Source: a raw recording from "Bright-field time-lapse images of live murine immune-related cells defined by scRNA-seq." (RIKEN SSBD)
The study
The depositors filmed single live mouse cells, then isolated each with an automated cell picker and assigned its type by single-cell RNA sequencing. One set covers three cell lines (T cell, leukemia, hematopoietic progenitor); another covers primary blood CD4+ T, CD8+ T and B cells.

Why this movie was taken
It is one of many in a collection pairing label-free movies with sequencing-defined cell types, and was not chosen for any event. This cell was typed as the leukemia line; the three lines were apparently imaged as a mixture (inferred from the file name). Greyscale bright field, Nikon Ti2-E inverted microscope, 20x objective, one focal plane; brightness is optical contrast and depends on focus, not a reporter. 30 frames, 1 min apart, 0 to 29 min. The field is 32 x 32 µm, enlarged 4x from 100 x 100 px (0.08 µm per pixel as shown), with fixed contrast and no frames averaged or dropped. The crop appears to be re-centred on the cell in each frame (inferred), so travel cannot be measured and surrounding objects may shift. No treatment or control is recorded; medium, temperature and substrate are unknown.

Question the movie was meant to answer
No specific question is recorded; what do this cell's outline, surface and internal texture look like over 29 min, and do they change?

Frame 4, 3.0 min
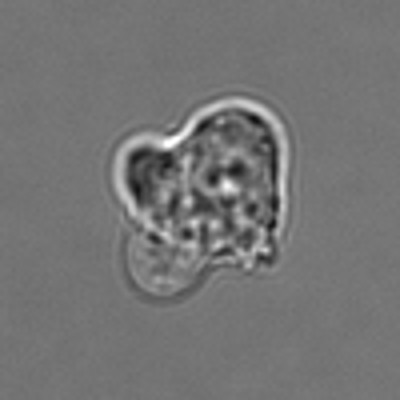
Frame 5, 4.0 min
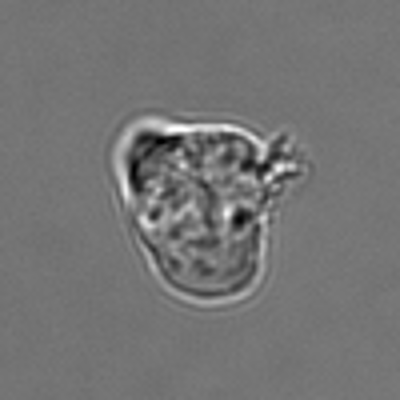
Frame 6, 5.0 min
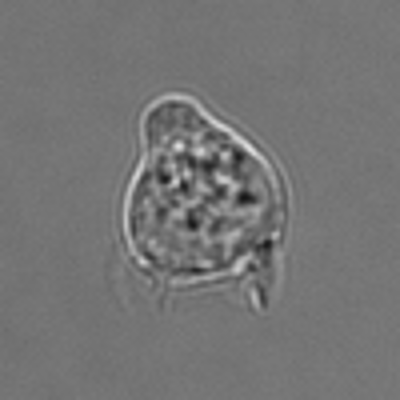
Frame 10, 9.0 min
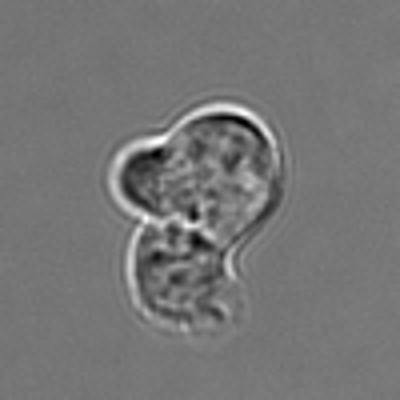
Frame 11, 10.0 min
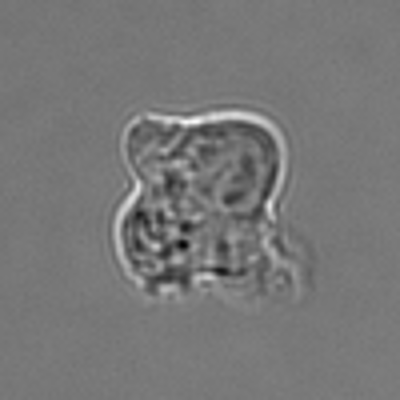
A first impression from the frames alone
The tail nearly vanishes several times and re-forms on the same side of the cell. Seen: the roughly 5 µm lobe flattens to a blunt corner at 4 min, again at 10 min and again at 18 min, and each time a lobe stands on the same side within a minute (5, 11, 19 min). The 18 min loss falls within the near-stall measured in the notes, yet the cell resumes with the lobe behind it. Established: polarized leukocytes keep a contractile uropod at the rear. Inference: the visible lobe may be a readout of a longer-lived rear domain (cortical linkers, RhoA/myosin, microtubule organizing centre) that stores polarity while the lobe itself is rebuilt. A fixed external cue or flow could also restore the same side.

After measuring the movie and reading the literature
A cell's tail flattens, then returns same side
In one crawling mouse leukemia cell the rear knob flattened clearly once and moderately once in 29 minutes, and both times it came back on the same side, where a dark patch had stayed visible; a tilt of the knob out of view could look the same.

What could not be tested comes first. One focal plane cannot tell a knob that retracts from one that tilts; one frame a minute can miss a brief loss of the rear; there are no markers and no cue-free control. A projection effect could by itself make the flattening.

The cell crawls with a rounded knob at its upper left and ruffles or bulges opposite. Travel can be recovered despite re-centring, because the faint background registers in 24 of 29 steps. The cell moves at a median 4.1 um/min toward the lower right, so the knob is the rear, and the dark patch in it lies opposite travel (median 15 degrees, 23 steps). Both are steady, so this does not prove that one follows the other.

Of the three claimed losses, one is firm. At 18 min the knob falls to 0.38 of its typical size and is back over two minutes. At 4 min it is a blunt corner by eye but a moderate dip by number (0.61), no deeper than several dips nobody claimed. At 10 min it is not lost: a corner and cleft remain while its dark look fades.

The stall is real: 1.6 and 1.4 um/min at 16 to 18 min. The next step is about 64 degrees off the mean heading, the one after is on it. In both flat frames the dark patch sits at the rear, 132 and 141 degrees against a mean of 127, and is the darkest of four sectors. Over the whole movie this holds in 24 of 30 frames; it fails at 16 and 17 min, just before the firm event, and at 5 and 10 min. So the optics support a rear that outlasts the knob, in two of two flat frames of one cell. Stored polarity and its molecular basis are untested.

Shading is a caution: up-facing rims are bright in this movie and the halo did not follow heading. The dark patch is less suspect because another cell's dark tail turns through most of a circle.

Among three other leukemia cells, one shows a knob shrinking to a dark cap and regrowing in place once, but later moves it, and that cap is not opposite travel. One never loses its tail. One has no stable rear.

The record is silent. The nearest work I opened, PMC2808253, already shows uropod proteins staying polarised while uropod-like protrusions come and go in drug-treated T cells. What is left is a label-free example in one cell with no recorded treatment. A z-stack every 5-10 s with an ezrin or myosin marker would decide.

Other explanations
1. Tilt or height change of a lobe that stays whole, seen in one focal plane: about 35% that it explains a good part; not excluded, and could produce the flattening by projection alone. For: at 5 and 10 min the lobe loses its dark look while still protruding; it is dark when flat. Against: no clear lobe-darkness anticorrelation over the movie (r -0.14).
2. Fixed optical shading: about 15% for the dark patch, more for the halo. For: up-facing rims are brighter here (about 26 against 7 facing down, though the lobe itself contributes), front bulges facing up also shine, and the halo did not follow heading. Against: plate11_21's dark tail goes round most of the circle as that cell turns, though that is another movie with its own shading.
3. External cue or flow restores the side: about 20%. Heading is steady (R 0.85). A cell with the same plate number drifted (-12,-2) um against (58,-83) um here, but may be from another well.
4. Segmentation or front bulges: about 10% for 18 min, about 40% for 4 min (parameter ranges).
5. True dispersal of the rear and chance regrowth on the same side: about 5-10%; the patch was at the rear in both flat frames, but 1 min gaps leave time for brief loss.

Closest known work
Nearest: PMC2808253 (opened). In nocodazole-treated CCRF-CEM T cells small uropod-like protrusions form transiently and retract, yet uropod proteins stay polarised. Same: rear identity outlasts uropod shape. Differs: drug-treated human T-cell line, frequent turning, markers present. What is left as new: only that a similar flattening is seen label-free in one mouse leukemia cell with no recorded treatment that keeps its heading.
PMC8595366 (opened): strong neutrophil rears resist reorientation through myosin II, and some cells turn then revert. Same: polarity outlasts an interruption. Differs: optogenetic stimulation in channels, no tail shape in the passages read. It cites Prentice-Mott 2016 (directional memory from long-lived cytoskeletal asymmetries), not found in the open search and not read.
PMC4197085 (opened): uropod F-actin oscillates with a 1.85-3.33 min period in medaka leukocytes, linked to speed boosts. Same: minute-scale change at a persistent rear. Differs: in vivo, F-actin rather than outline.
PMC3619129 (not opened, abstract): ERM and flotillins promote T-cell uropods. Same: rear domain. Differs: no repeated loss and regrowth in the abstract.

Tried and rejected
- Bright halo as a rear marker: highest in the rear sector in 29/30 frames, dropped because up-facing rims are bright here and it did not track heading.
- Lobe size against darkness as a height exchange: r -0.14, not supported.
- Three independent same-side regrowths: rejected. One is not a loss; in the other two the patch never left the rear in the flat frame.
- plate2_39 as a quantified repeat: rejected, patch not opposite travel (35% of 17 steps); plate15_22 44% of 16. plate11_21 does agree (78% of 27).
- Narrow-strip background registration: overfitted, replaced by masked correlation. Only 19/28 closures agreed in this movie, some because shifts hit the search limit; a wider search left 24/29 usable steps. Whether the texture is fixed to dish or camera was not tested.
- Not run: a shading test of the dark patch outside the lobe sector, and a permutation test of the dark patch against heading.

